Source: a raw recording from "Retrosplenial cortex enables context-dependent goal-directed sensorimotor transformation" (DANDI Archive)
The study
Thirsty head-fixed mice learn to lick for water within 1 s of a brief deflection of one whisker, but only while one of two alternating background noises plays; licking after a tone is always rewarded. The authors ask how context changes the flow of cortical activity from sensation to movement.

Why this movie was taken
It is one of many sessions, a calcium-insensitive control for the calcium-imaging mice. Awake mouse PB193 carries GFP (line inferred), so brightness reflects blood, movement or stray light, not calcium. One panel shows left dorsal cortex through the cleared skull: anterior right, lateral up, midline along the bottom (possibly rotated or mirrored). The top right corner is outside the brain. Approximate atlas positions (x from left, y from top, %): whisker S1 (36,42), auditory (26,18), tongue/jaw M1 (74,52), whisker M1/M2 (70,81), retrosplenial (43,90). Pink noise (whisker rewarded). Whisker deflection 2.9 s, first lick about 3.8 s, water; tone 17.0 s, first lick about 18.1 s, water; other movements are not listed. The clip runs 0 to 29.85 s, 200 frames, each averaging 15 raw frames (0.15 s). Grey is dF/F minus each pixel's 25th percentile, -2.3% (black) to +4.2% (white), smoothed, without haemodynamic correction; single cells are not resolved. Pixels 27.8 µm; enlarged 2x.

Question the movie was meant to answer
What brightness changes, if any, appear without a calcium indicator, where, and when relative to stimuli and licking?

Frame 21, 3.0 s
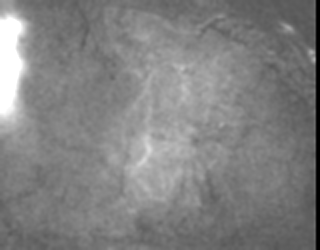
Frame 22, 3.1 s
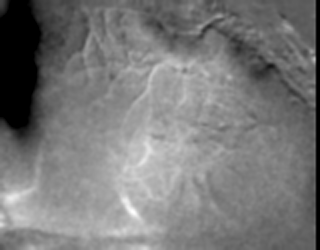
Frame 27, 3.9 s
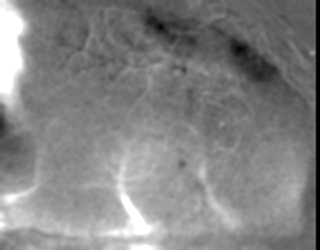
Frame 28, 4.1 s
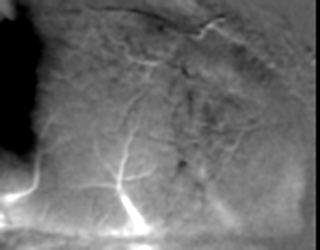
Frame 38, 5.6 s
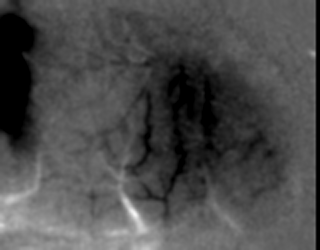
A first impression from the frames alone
Midline-draining veins lose apparent blood first and stay pale while neighbouring arterioles dilate. Seen: the veins brighten at 3.1-3.3 s. They are still bright at 5.1-5.8 s, when arteriolar lines a short distance away are at their darkest. The same order recurs after the tone, with veins bright by 17.9 s and arterioles darkest at 19.5-20.4 s. Opposite signs in adjacent vessels are hard to produce by one rigid shift. Known: large draining veins lose haemoglobin early in locomotion in other mice (PMC11931294). Inference: movement-related pressure empties the veins while arterial inflow starts. A rise in venous oxygenation or a held tilt could also brighten veins.

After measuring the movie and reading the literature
Midline veins brighten before arterioles darken around movement
In six of seven bouts from three head-fixed mice, large veins draining to the brain's midline brightened, as if losing blood, before nearby arterioles darkened as if filling; a 2025 study of running mice already reported this order, and blood loss is inferred here, not measured.

What could not be tested comes first: no raw frames, vessel widths, pressure or body video were available, so blood loss and its cause are inferred. What is seen is a brightness order. In 6 of 7 bouts from three GFP mice, veins draining to the midline brighten before arterioles darken.

In the main movie (PB193) the whisker-bout vein goes from level with its surroundings at 3.0 s to at least 1.4% brighter at 3.3 s, and is still 2.5% brighter at 5.55 s, when an arteriole is 0.95% darker than its flanks. With masks drawn in the other bout, onsets are 3.15 against 3.3 s, and 17.1 against 17.55 s. That is only one to three frames; the longer lead of 0.8-0.9 s comes from half-times, which favour the faster signal. The vein's half-rise precedes the first lick in all seven bouts, so water is not the trigger.

Is it movement of the image? In part. Brief jerks flip the same veins dark then bright, several surges last under half a second, and vein and skull-edge changes coincide. But in the main bouts the vein profile is a symmetric peak, mostly without dark flanks, and it keeps 97% and 104% of its contrast when edge residual is 10% and 31%. Axial tilt or focus remains possible.

Several results cut against a simple story. Persistence at the arteriolar minimum is 14% in PB201 and 18% in PB191's first bout; where it lasts in PB191 (76-78%) the edge is still moving. In PB191's tone bout the vein was already surging and no onset could be set. Only 14 of 19 surges are followed by an arteriolar fall, against about 9-10 expected by chance. The PB191 vein flips dark and back within 0.3 s, which suits a jerk as well as refilling. In one bout the vein starts at 2.85 s, just before the deflection.

The best reading remains less blood in the veins around movement, then arteriolar filling (about 60%), with image motion the main rival (about 30%). Display clipping and averaging blur size and timing, but do not by themselves make neighbouring vessels change in opposite directions.

The source paper uses these mice only as controls; I found no vessel description in the passages searched. The order is already known: Eyre and colleagues (PMC11931294) showed it with haemoglobin imaging in 40 running mice. What is left is a new setting, and a warning that brightness near retrosplenial veins can rise before licking without calcium. Interest is low.

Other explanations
1. Movement, tilt or focus changing how the vein is imaged (about 30% as main cause; likely for the brief surges). For: zero-lag correlation 0.38-0.49; dark-bright flips at 12.9 s; edge-motion components explain 73-84% of vein contrast, though 59-90% of arteriole contrast too, so this does not discriminate; the PB191 vein flips dark at 4.8-4.95 s and back by 5.1 s. Against: symmetric flankless profile, persistence after edge residual falls in the main movie. The decisive test, registration of raw frames plus a focus measure, could not be run.
2. Venous oxygenation rise (about 5% early, more open after 5 s). Onset precedes arteriolar darkening, by one frame only in the main whisker bout. Excitation 488 nm and emission 525/50 lie on both sides of the haemoglobin isosbestic point near 500 nm, so effects partly cancel (established knowledge, approximate). Two-wavelength test not available.
3. Dural rather than pial veins: unresolved at 27.8 µm through skull.
4. Calcium: excluded only if the marker is GFP, which is inferred.
5. Processing. The 25th-percentile subtraction sets zero separately per pixel, so absolute level is arbitrary but order in time is not. Clipping flattens peaks; 15-frame averaging limits timing to 0.15 s; smoothing blurs width. The wider-scale same-mouse movie, unclipped at 3.3 s, shows the same rise. None of these alone makes opposite signs in neighbouring vessels (under 5%).

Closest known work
PMC11931294 (Eyre 2025, opened): awake head-fixed mice on a treadmill, 40 mice, 2343 locomotion bouts, multi-wavelength reflectance. Same: early fall in total haemoglobin in large veins joining the sagittal sinus, before the rise in whisker-cortex arteries; later venous rise above baseline; example map with vein decrease from 1 s and arterial increase from 2 s; intracranial pressure discussed, not measured. Differs: locomotion rather than a licking task; haemoglobin measured rather than inferred from GFP; older, partly diseased mice. New here: only the setting, and veins still pale at the arteriolar minimum in some bouts.
PMC4181491 (Gao and Drew 2014 abstract, opened): most dural vessels constrict in locomotion, all pial vessels dilate, veins more slowly. Differs, and partly against: pial veins there dilate.
PMC12119086 (GFP haemodynamic occlusion, opened): GFP brightens transiently at locomotion onset, attributed to vasoconstriction; the sagittal sinus suspected in ACC. No vein-before-arteriole sequence in the passages read.
PMC4555186 (Huo 2015): not in the open collection, not read.

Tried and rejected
Regression on skull-edge motion: explains arterioles as well as veins, so not a valid control. Registration and vessel width: impossible without raw F. Claim that veins stay pale in general: rejected (14% and 18% in two bouts; PB191 vein dark later). Claim that every vein surge leads to arteriolar dilation: 14 of 19 against 42-56% by chance, too weak. Claim that the vein follows edge motion: half-rise times support it in PB193 (3 of 3 bouts) but reverse it in the other 4 bouts. Lead of 0.8-1.8 s: half-time measure only; onset leads are 0.15-1.65 s. Searches for licking, fidget or abdominal coupling found no closer paper.

